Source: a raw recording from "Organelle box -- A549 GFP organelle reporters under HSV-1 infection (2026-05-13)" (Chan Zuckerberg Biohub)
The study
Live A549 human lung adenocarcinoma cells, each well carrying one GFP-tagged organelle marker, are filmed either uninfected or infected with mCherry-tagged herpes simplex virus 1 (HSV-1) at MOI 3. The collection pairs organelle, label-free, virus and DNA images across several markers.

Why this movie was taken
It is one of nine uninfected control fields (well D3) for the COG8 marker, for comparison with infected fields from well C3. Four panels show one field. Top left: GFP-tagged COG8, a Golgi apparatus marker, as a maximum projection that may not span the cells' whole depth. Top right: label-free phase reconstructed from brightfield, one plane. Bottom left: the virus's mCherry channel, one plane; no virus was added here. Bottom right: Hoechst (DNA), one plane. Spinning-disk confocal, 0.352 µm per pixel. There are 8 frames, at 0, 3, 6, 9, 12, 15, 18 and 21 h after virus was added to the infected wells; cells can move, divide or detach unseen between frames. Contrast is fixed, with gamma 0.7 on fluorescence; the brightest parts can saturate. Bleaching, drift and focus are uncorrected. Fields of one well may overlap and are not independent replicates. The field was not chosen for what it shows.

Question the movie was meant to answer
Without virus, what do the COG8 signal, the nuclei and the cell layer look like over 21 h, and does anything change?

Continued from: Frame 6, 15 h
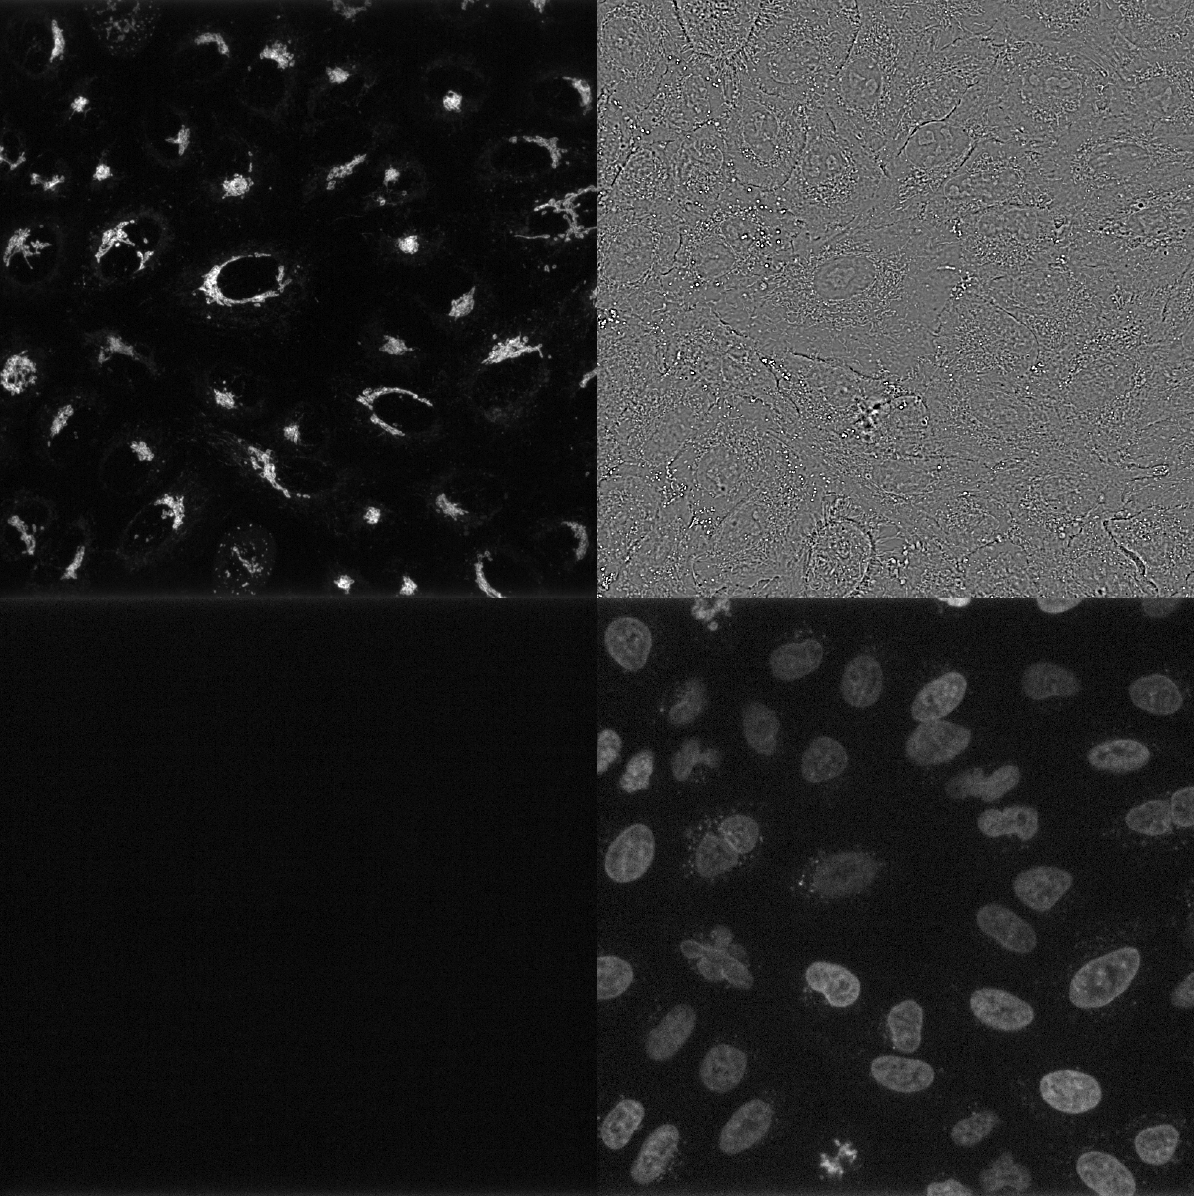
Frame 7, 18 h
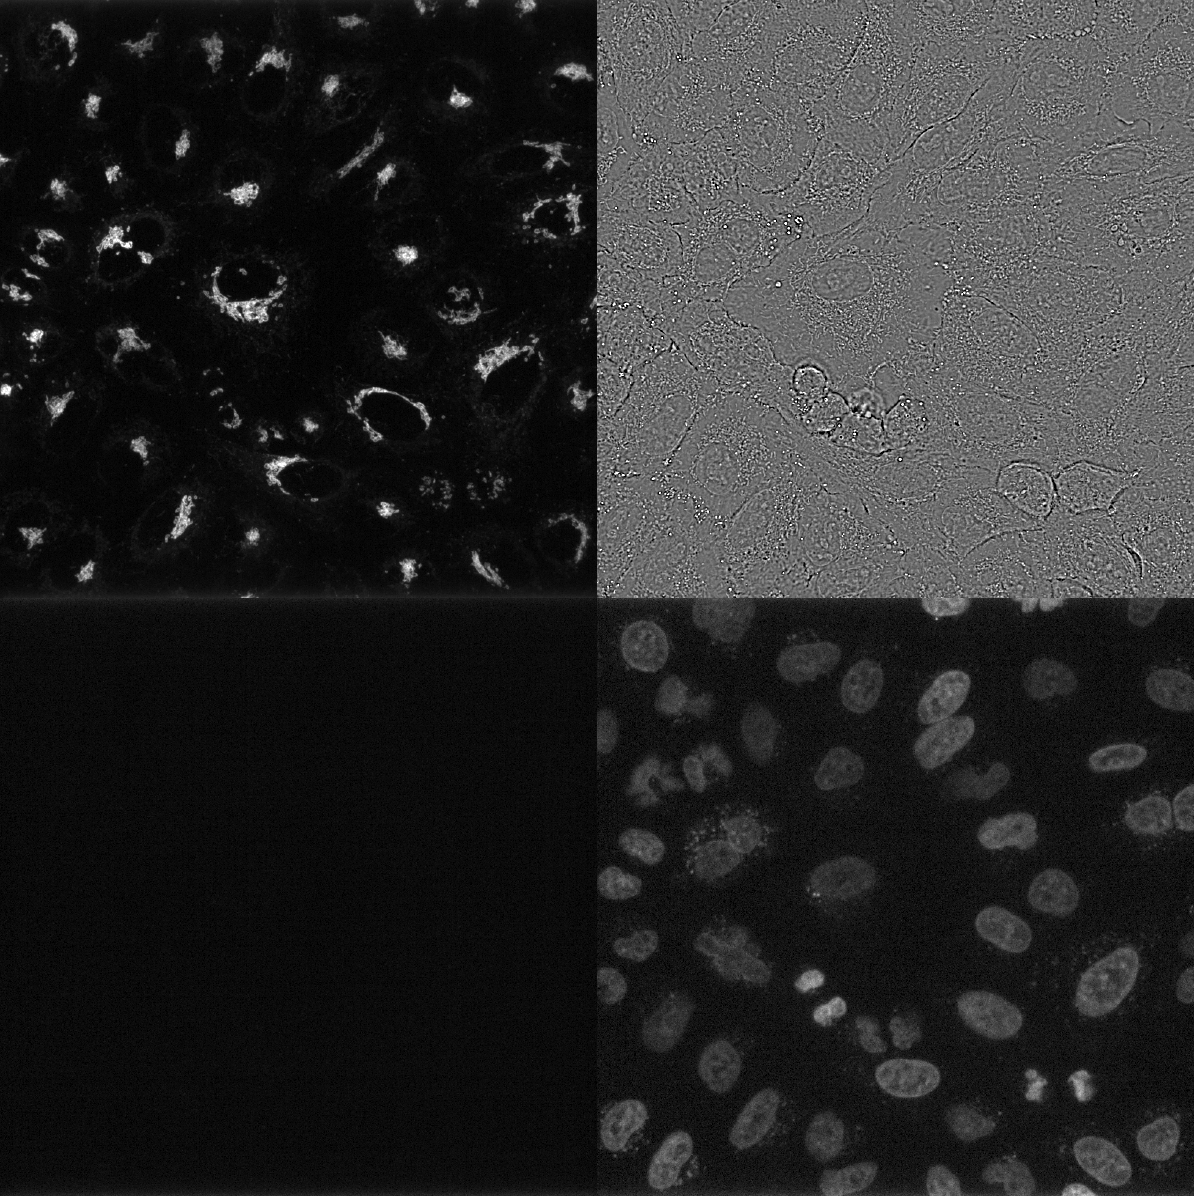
Division continues in the closed layer, so confluence has not yet stopped the cycle. At lower right, a smooth interphase nucleus has become two condensed chromosome masses in paired rounded cells, a late anaphase or telophase stage. COG8 went from compact to similarly dispersed puncta in both daughters, so each inherits Golgi fragments. The prometaphase cell at the bottom has probably finished dividing: two nuclei lie there, with a gathered Golgi in view beside one; the other's may lie beyond the field edge. The top-edge cell that held condensed chromosomes also has decondensed DNA again.

The two left-edge cells whose Golgis had loosened by 15 h have both been replaced by paired nuclei, strengthening the link between loosening and G2. The lower pair's COG8 is mostly gathered, while the upper pair's is still in several pieces, probably mid-reassembly.

The Hoechst-bright cell and its neighbour apparently divided too, leaving four small cells around the granules. The brighter, smaller nuclei could be telophase or dying; the gathering COG8 favours division.

A nucleus right of centre has rounded as its compact Golgi loosened into arcs, possibly G2. The paired-nucleus cell at the right edge remains undivided, and the central crescent has thickened beneath its nucleus. mCherry stays blank.

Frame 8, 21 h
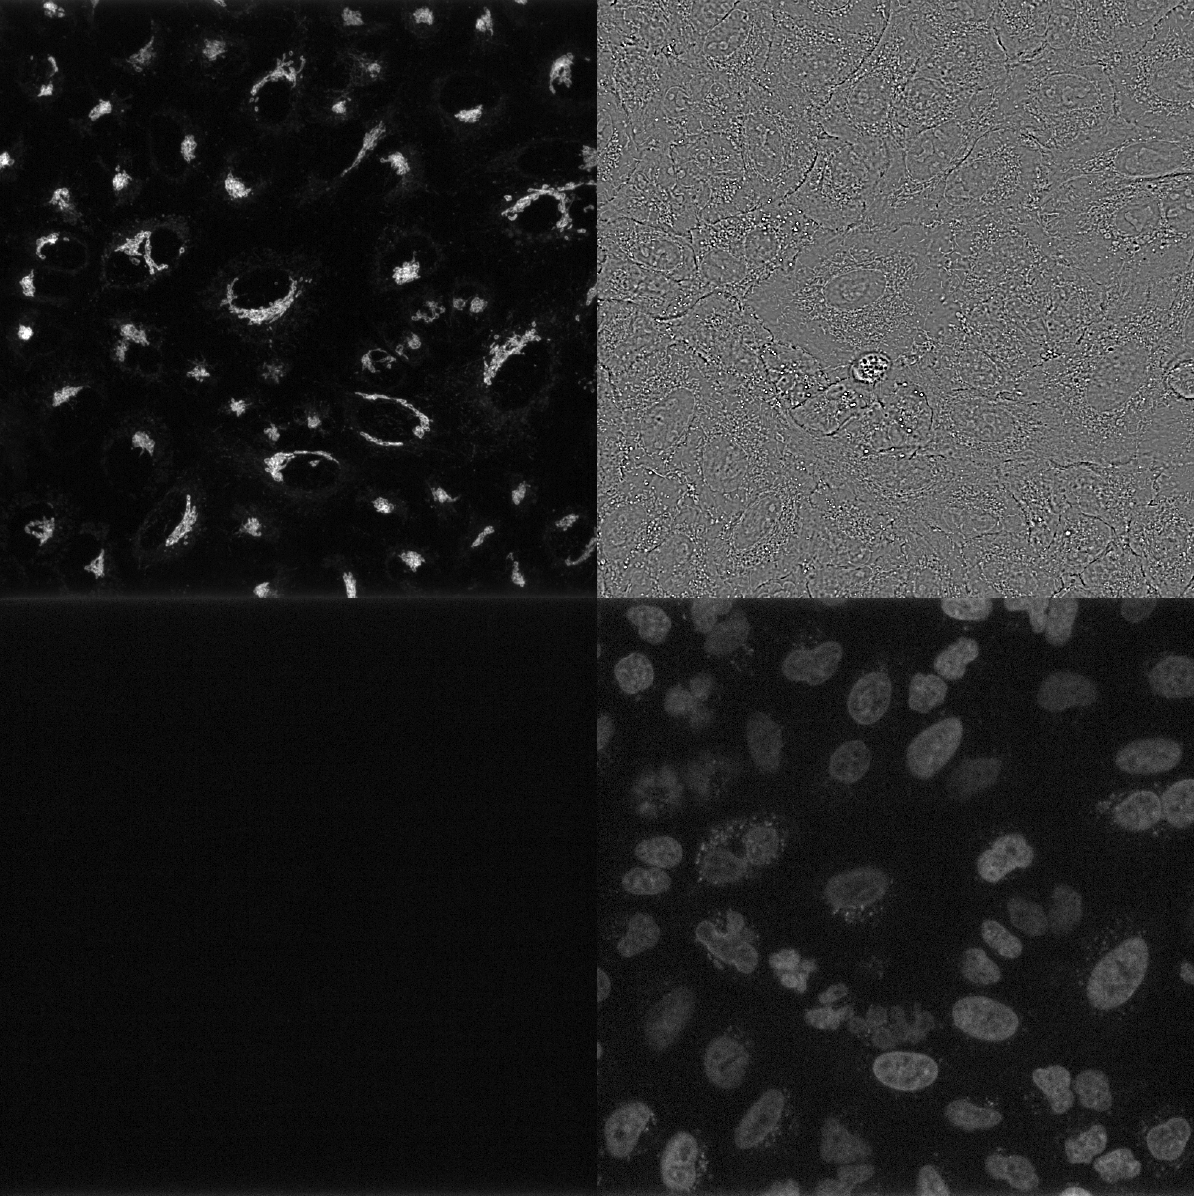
The uninfected layer is still dividing at 21 h, with about 60 nuclei in view. The cell right of centre with a rounded nucleus and loosened Golgi has become two nuclei beside several COG8 pieces, supporting my G2 suggestion. Its neighbour, which had a compact Golgi, has also divided, so visible loosening at the previous frame is not required. Paired nuclei likewise replace single ones near the top, in the upper-left corner and at lower right, where the late-anaphase daughters now have decondensed nuclei and compact Golgis.

The four small cells around the granules have flattened, with gathered COG8 but lobed nuclei. That favours telophase over death at 18 h and again links some lobing to nuclear re-formation. Beside them a granule-filled round body holds a weak COG8 patch and almost no Hoechst. It is probably the remnant of the cell lost by 9 h, though a continuous track is not possible; I detect no loss of a cell with a visible nucleus. At the right edge a cell has rounded as its COG8 cluster was reduced to a few puncta, probably entering mitosis.

The central crescent persists. Across 21 h, then, full Golgi dispersal was mostly mitotic and reversible, against interphase remodelling, with mCherry blank.

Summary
Uninfected A549 cells maintain a COG8-labelled Golgi beside each nucleus, take it apart at mitosis and rebuild it in each daughter. Microtubules and mitotic kinases are known from other work to control this cycle; the movie shows only its outcome.

At 0 h most Golgis were compact or crescent-shaped, while rounded cells with condensed chromosomes had only scattered puncta. By 3 h the dividing cells had been replaced by paired nuclei. Most had gathered Golgis, so reassembly often fits within one 3 h interval, but one pair still had separate pieces and then came to share a single Golgi, probably as a binucleate cell. Other new daughters (9, 15, 18 and 21 h) also had several Golgi pieces. Cells spread into the gaps, cutting bare area from about 14% to none by 12 h, when several interphase Golgis had loosened.

Divisions then continued at 15, 18 and 21 h despite confluence, raising the field from about 33 nuclei to about 60, counting edge cells and with some error from lobed nuclei. Interphase Golgis lengthened, curved and regathered, and the central cell kept a perinuclear crescent throughout. One cell with COG8 but no visible nucleus was lost between 6 and 9 h, probably leaving the granular body seen later.

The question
The movie answers this clearly for the layer and partly for the organelle and nuclei. Without virus, COG8 stays mostly perinuclear, nuclei keep cycling, and an incomplete layer (0 to 9 h) becomes closed (12 h onward) and more crowded (21 h). Full dispersal accompanies condensed chromosomes (0, 3, 15 and 18 h) and reverses. Partial loosening also occurs in cells with uncondensed nuclei: most such single-nucleus cells at 12 and 15 h divided or entered mitosis within 3 h, while two with paired nuclei did not. It should therefore not be attributed to virus by itself in infected wells. Lobed nuclei are present from the start. The mCherry channel stays blank. The 3 h gaps hide division timing and possible further cell loss. Two other fields of this well gained nuclei similarly, but they are not independent replicates, and this field alone cannot show what infection does.

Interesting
1. Large cells with long, curved Golgis, including the central cell and the paired-nucleus cell at right, showed no division over 21 h. The paired-nucleus cell at left appears to come from a division between 0 and 3 h, and then stayed undivided with both nuclei around one Golgi. Failed cytokinesis could explain it; in other work, forcing mitosis with an intact Golgi ribbon causes binucleation [PMC10941482], but nothing here tests that. The others may be polyploid, binucleate or out of the cycle. Confidence is moderate for the left cell's origin and for the lack of later division, and low about why. Shorter intervals with a FUCCI reporter, DNA content and a membrane marker would test this.

2. Small Hoechst-positive puncta outside nuclei become commoner, from about 10 detected at 0 h to 60 to 90 at 15 to 21 h, more than the rise in nuclei. Two other uninfected fields show the same trend. They favour the Golgi side of some nuclei, including the central cell's, but most do not lie on COG8 signal, which makes GFP crossover unlikely. Dye trapped in lysosomes, which also gather there, is my first guess; cytoplasmic DNA is possible. Confidence is high for the increase and low for the cause. LysoTracker, a DNA antibody and a no-Hoechst control would separate these.

3. Some daughters form lobed nuclei, notably around the granules at 21 h, while one flower-shaped nucleus persists undivided. Segregation errors, or stress from Hoechst and light, could contribute. Confidence is moderate for the lobing and low for the cause. Faster z-stacks with a lamin marker and a dye-free, low-light control would test it.

